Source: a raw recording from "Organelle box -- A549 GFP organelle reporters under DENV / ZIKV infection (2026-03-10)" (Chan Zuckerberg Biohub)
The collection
Live A549 human lung adenocarcinoma cells, each well carrying one GFP-tagged organelle marker, were imaged in 3D every 6 h on a spinning-disk confocal under Dengue virus infection, Zika virus infection or no infection (two control wells). With the ACTB marker there are 31 uninfected, 16 Dengue and 15 Zika fields.

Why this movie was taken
It is one field of uninfected control well B3, a reference for the infected wells; it was not chosen for any event. Left: GFP-tagged ACTB, a marker for the actin cytoskeleton, as the archive's maximum projection, which may not span the cells' whole depth; gamma 0.7, fixed contrast, and the brightest parts can saturate. Right: label-free phase of the same field, one plane, reconstructed from brightfield. There are only 4 frames, at 0, 6, 12 and 18 h after the first; filming began a few hours after virus was added to the infected wells. Scale 0.353 µm per pixel. Cells can move, divide or detach unseen between frames. Bleaching, drift and focus are not corrected. Virtual-stain channels are not shown. Fields of one well may overlap and are not independent replicates.

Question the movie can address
Without virus, how do cell number, shape, spreading and the level and distribution of the ACTB signal compare across 18 h, and what, if anything, changes?

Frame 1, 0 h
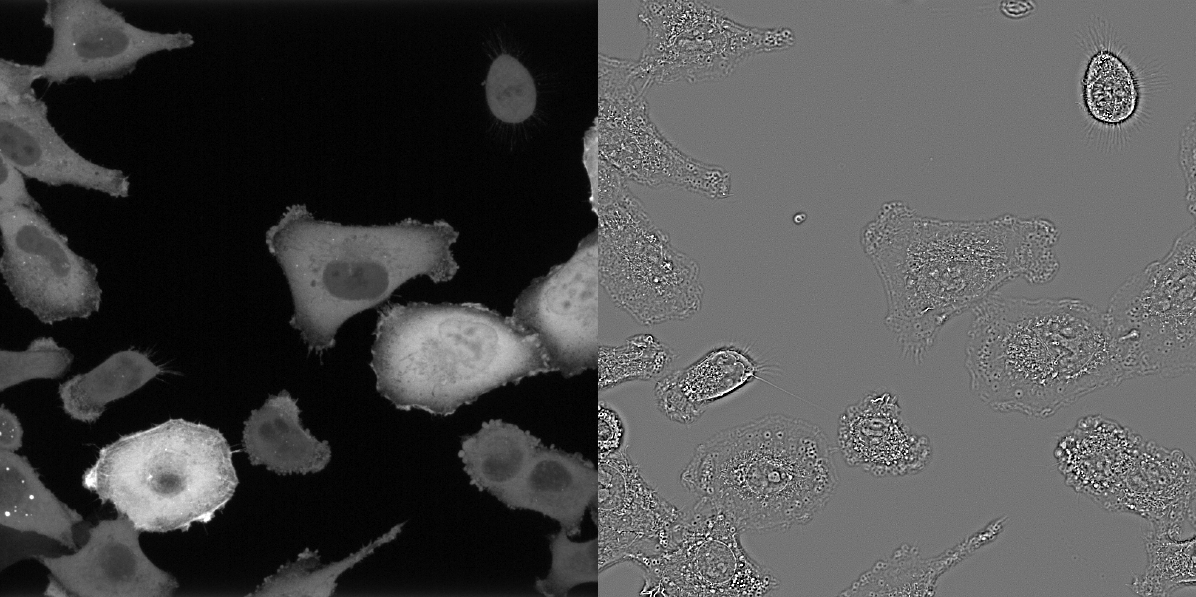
These A549 cells, derived from lung epithelium, are adhering and crawling as separate cells or in small loose contacts; they cover only about 36% of the field, leaving open substrate to spread into. Their shape depends on actin cycling between soluble monomers and filaments: polymerisation pushes out lamellipodia and filopodia, while myosin pulling on bundles draws in the rear. GFP-ACTB reports both pools, so the smooth cytoplasmic haze is probably largely unassembled actin, and the darker nuclei of most cells show that it is less concentrated there. The large oval cell and the cell touching it are exceptions: their nucleoplasm is about as bright as their cytoplasm and only nucleolus-like patches stay dark. Filaments stand out mainly at cell margins, as ruffles and short spikes, and most clearly as edge bundles in the brightest cell. That cell's high signal probably reflects more tagged protein, since brightness varies widely between neighbours, and need not mean more filament assembly.

One elongated cell looks polarised for migration, with a broad ruffled front and thin fibres opposite that are probably retraction fibres. A compact, high-contrast cell with fibres radiating all round covers little area and has no clear dark nucleus, only a faint irregular patch; loss of the nuclear boundary favours rounding for mitosis, though detaching or still spreading remains possible. Another cell holds bright puncta, possibly tagged-actin aggregates. Two nuclei lie close together in one cell body or a tightly apposed pair.

Without virus, the coming 6 h samples test how much cell number, spreading and actin vary on their own.

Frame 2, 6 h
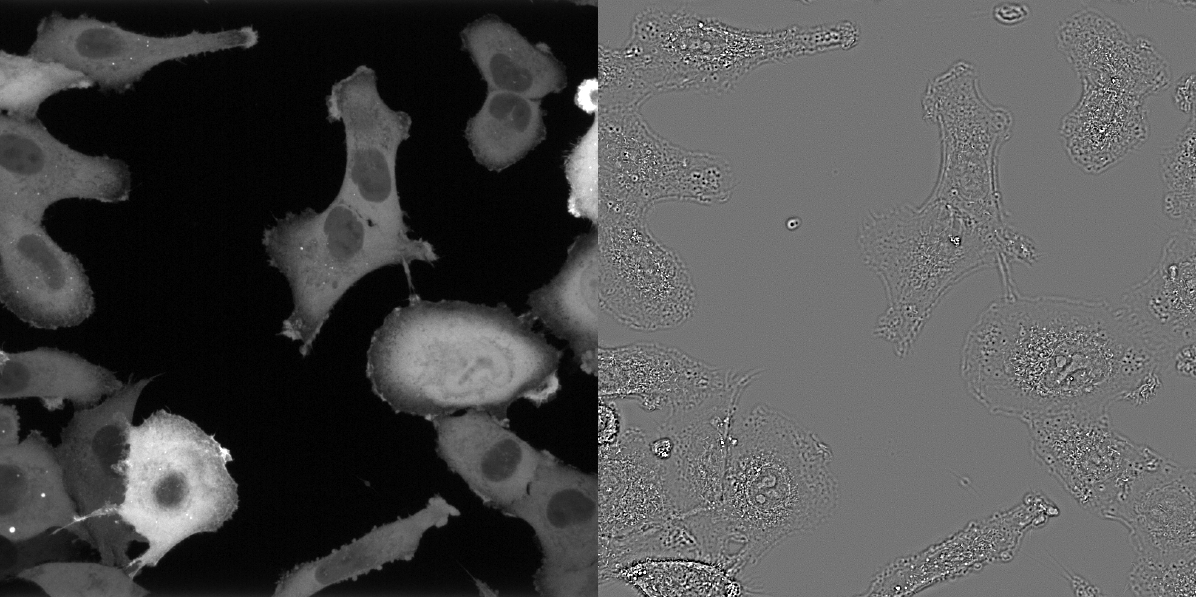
Without virus, these cells keep dividing, spreading and crawling, and covered area has risen from about 36% to 44%. The compact cell with radiating fibres has been replaced by two flattened cells meeting at a narrow boundary, each about as strongly labelled as it was. It was therefore probably rounding for mitosis, with the fibres as retraction fibres that held its footprint, although division itself fell between samples. The central cell, which had one nucleus, is now a body with two somewhat smaller nuclei and a slit between them, most likely daughters still in close contact. A binucleate cell or a newly arrived neighbour is less likely.

Migration also remodels the field. The central pair has extended away from its bright oval neighbour but stays linked by a thin actin-containing strand, either a retraction fibre or a protrusion. The brightest cell has gone from rounded to fan-shaped with a trailing tail, and a very weakly labelled cell now lies against it. The two small cells that flanked it, the elongated one among them, are no longer recognisable, so they have moved, changed shape or detached. Another very bright cell reaches further into the field at one margin. The two close nuclei noted earlier now probably sit in separate cells. Ruffles still mark the edges and cell-to-cell brightness still varies widely, with no clear field-wide shift in ACTB.

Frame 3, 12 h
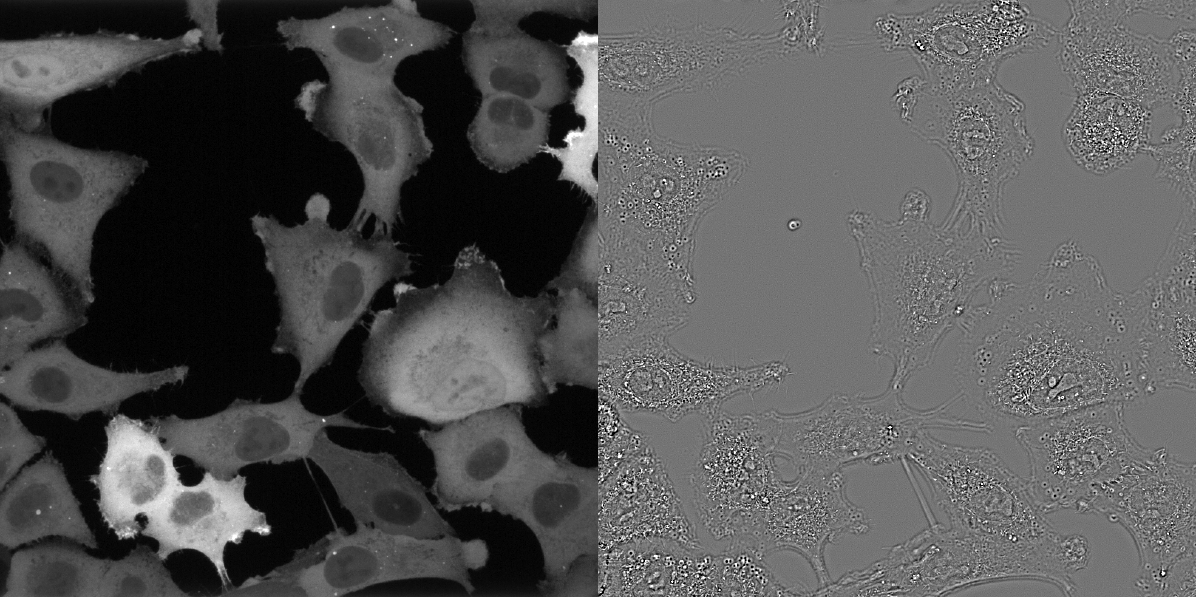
The uninfected cells keep proliferating and migrating into the open substrate, and now cover about 59% of the field. The brightest cell, with one nucleus at 6 h, has been replaced by two similarly bright cells joined side by side. The likeliest explanation is division, with both daughters inheriting the mother's high tagged-actin level, which each matches closely, though mitosis itself was not sampled. One of them has a curved or lobed nucleus, perhaps indented by dense perinuclear cytoplasm.

The central pair has pulled apart into two cells with thin fibres between them, which favours separating daughters over a binucleate cell. The presumed daughters of the compact cell remain together, so post-division separation varies without virus.

The large oval cell has polarised, with a broad ruffled front opposite a smooth, probably contractile rear; its nucleoplasm still matches its cytoplasm in ACTB. Three cells now occupy the lower gap, joined to neighbours by taut actin strands. Two carry ordinary levels of ACTB and one is labelled only about half as strongly. They probably crawled in, but identities are uncertain after 6 h. Actin still marks ruffles and spikes. Typical signal within cells is about a tenth lower than at 0 h, a small drift that spreading, a changing mix of cells or bleaching could each produce.

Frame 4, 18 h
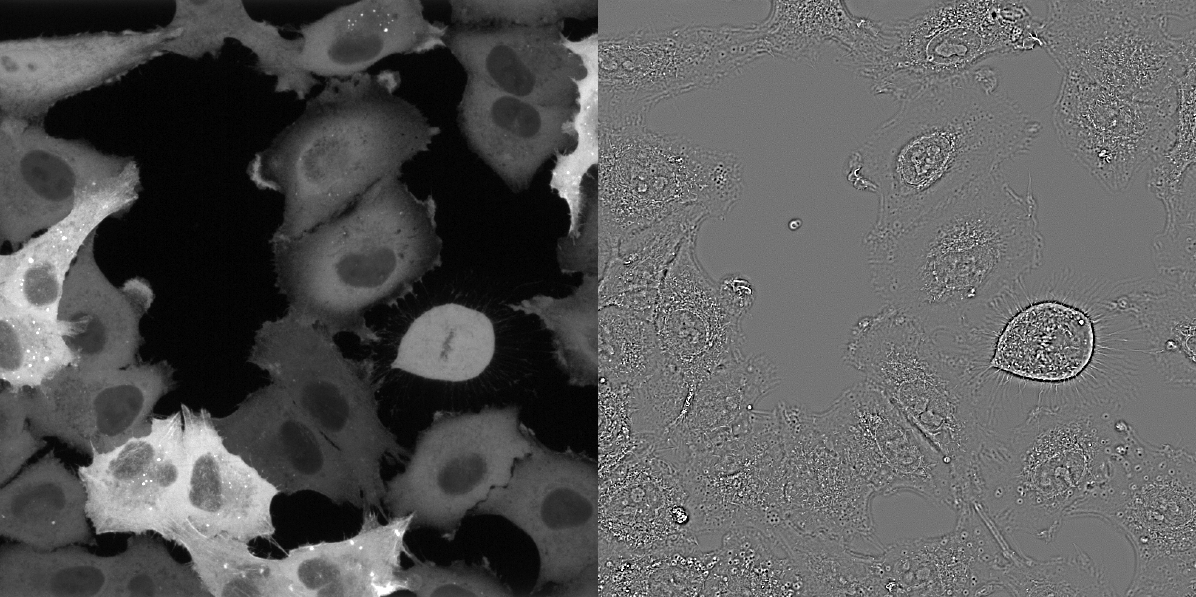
One cell is now caught in mitosis, in the spot the large oval cell held at 12 h, so that cell is its likeliest source. It has rounded up to about a third of that footprint, and a dark, ragged bar replaces the nucleus, best read as chromosomes at a metaphase plate excluding tagged actin. Fine retraction fibres radiate across its former footprint; mitotic cells typically stay loosely attached by such fibres (PMC7423972), which supports the mitotic reading of the similar cell at 0 h. It outshines most neighbours, but so did the oval cell, and its cytoplasmic ACTB level is essentially the same, so it changed shape without a visible rise in level.

Migration changes the local ACTB level. Bright, punctate cells now line one margin and others of similar brightness fill the lower edge against the bright pair; no comparable cells were in either place at 12 h, so they probably crawled in. The bright pair has spread and shows stress-fibre-like bundles. One member has a large and a small nuclear body, so its curved nucleus at 12 h was probably lobed or fragmenting rather than merely indented.

Two very weakly labelled cells, nearly matched in level, lie side by side along a straight slit where one such cell was close by at 12 h. They may be its daughters or two dim cells that met; nuclei larger than the earlier cell's give no support to a recent division. Two central cells also lie side by side, possibly the separated pair re-joined, and the compact cell's presumed daughters remain together. Cells cover about 68% of the field, and most stay spread and moderately labelled, so uninfected cells vary through division and movement, without a uniform rise in actin.

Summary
A549 cells crawl by coupling actin assembly at protruding margins to myosin-driven retraction, and they rebuild this cytoskeleton when they divide. At 0 h they were separate or loosely touching, with ruffles and spikes at their edges and one compact, fibre-anchored cell without a clear nucleus. By 6 h that cell had been replaced by two flattened cells, and the central cell by a body with two nuclei, both probably products of division. By 12 h the central pair had drawn apart, the brightest cell had been replaced by a similarly bright pair, the large oval cell had a broad ruffled front, and three cells, one very weakly labelled, occupied the lower gap. At 18 h a rounded cell, probably the former oval one, had a metaphase-like bar and radiating retraction fibres. Bright cells, many with puncta, had appeared at one margin and along the lower edge, and two very dim cells lay side by side in the former gap. Only the cell at 18 h shows a mitotic figure clearly; the divisions and most cell identities are inferred across 6 h gaps.

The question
This movie answers it partly. Covered area rises from about 36% to 44, 59 and 68%, and cells with a visible nucleus from roughly 16 to 24, through probable divisions and through cells entering the field; their shares cannot be separated. Shapes keep changing between elongated, fan-shaped, spread and rounded. Some presumed daughters spread further (the compact cell's pair from about 1,250 to 1,900 µm² between 6 and 18 h), while the mitotic cell shrinks to about a third of its likely source's footprint. Tagged ACTB stays mostly diffuse, with enrichment at ruffles, spikes and edges; stress-fibre-like bundles and puncta are clearest in bright cells at 18 h. Its level differs several-fold between cells, far more than over time: typical signal within cells drifts down about 14%, which spreading, cell mix or bleaching could explain, while local brightening at 18 h follows bright cells. Three other uninfected fields also gain cover, with smaller declines of 2–10%. Four fields are still too few for a baseline, and infected fields were not compared.

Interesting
First, the probable daughters behave differently: the compact cell's pair stays together from 6 to 18 h, while the central pair separates by 12 h and two cells there are in contact again at 18 h. This could reflect differences in motility, adhesion or completion of abscission. Confidence is moderate; frequent imaging with a midbody marker would test it.

Second, the large oval cell's nucleoplasm is about as bright as its cytoplasm at 0–12 h, whereas most nuclei measured have roughly 0.3–0.7 of the cytoplasmic level. It is not alone: the cell touching it at 0 h and a bright elongated cell at 12 h look similar. Dark nucleolus-like patches show through, which overlying cytoplasm should mask in a maximum projection, so more nuclear actin is somewhat favoured over actin above or below the nucleus. Confidence is high in the contrast, low in its cause; single optical sections with a nuclear dye would separate these.

Third, the bright pair's curved nucleus at 12 h precedes a large and a small nuclear body in one member at 18 h. It could be lobed, binucleate or fragmented after faulty segregation. A link to high tagged-actin expression is doubtful, because ordinarily labelled cells in other uninfected fields also have lobed or multiple nuclear bodies. Confidence is low, because identity and cell boundaries are uncertain. DNA and lamin markers, with nuclear defects scored against ACTB level in many tracked cells, would test it.

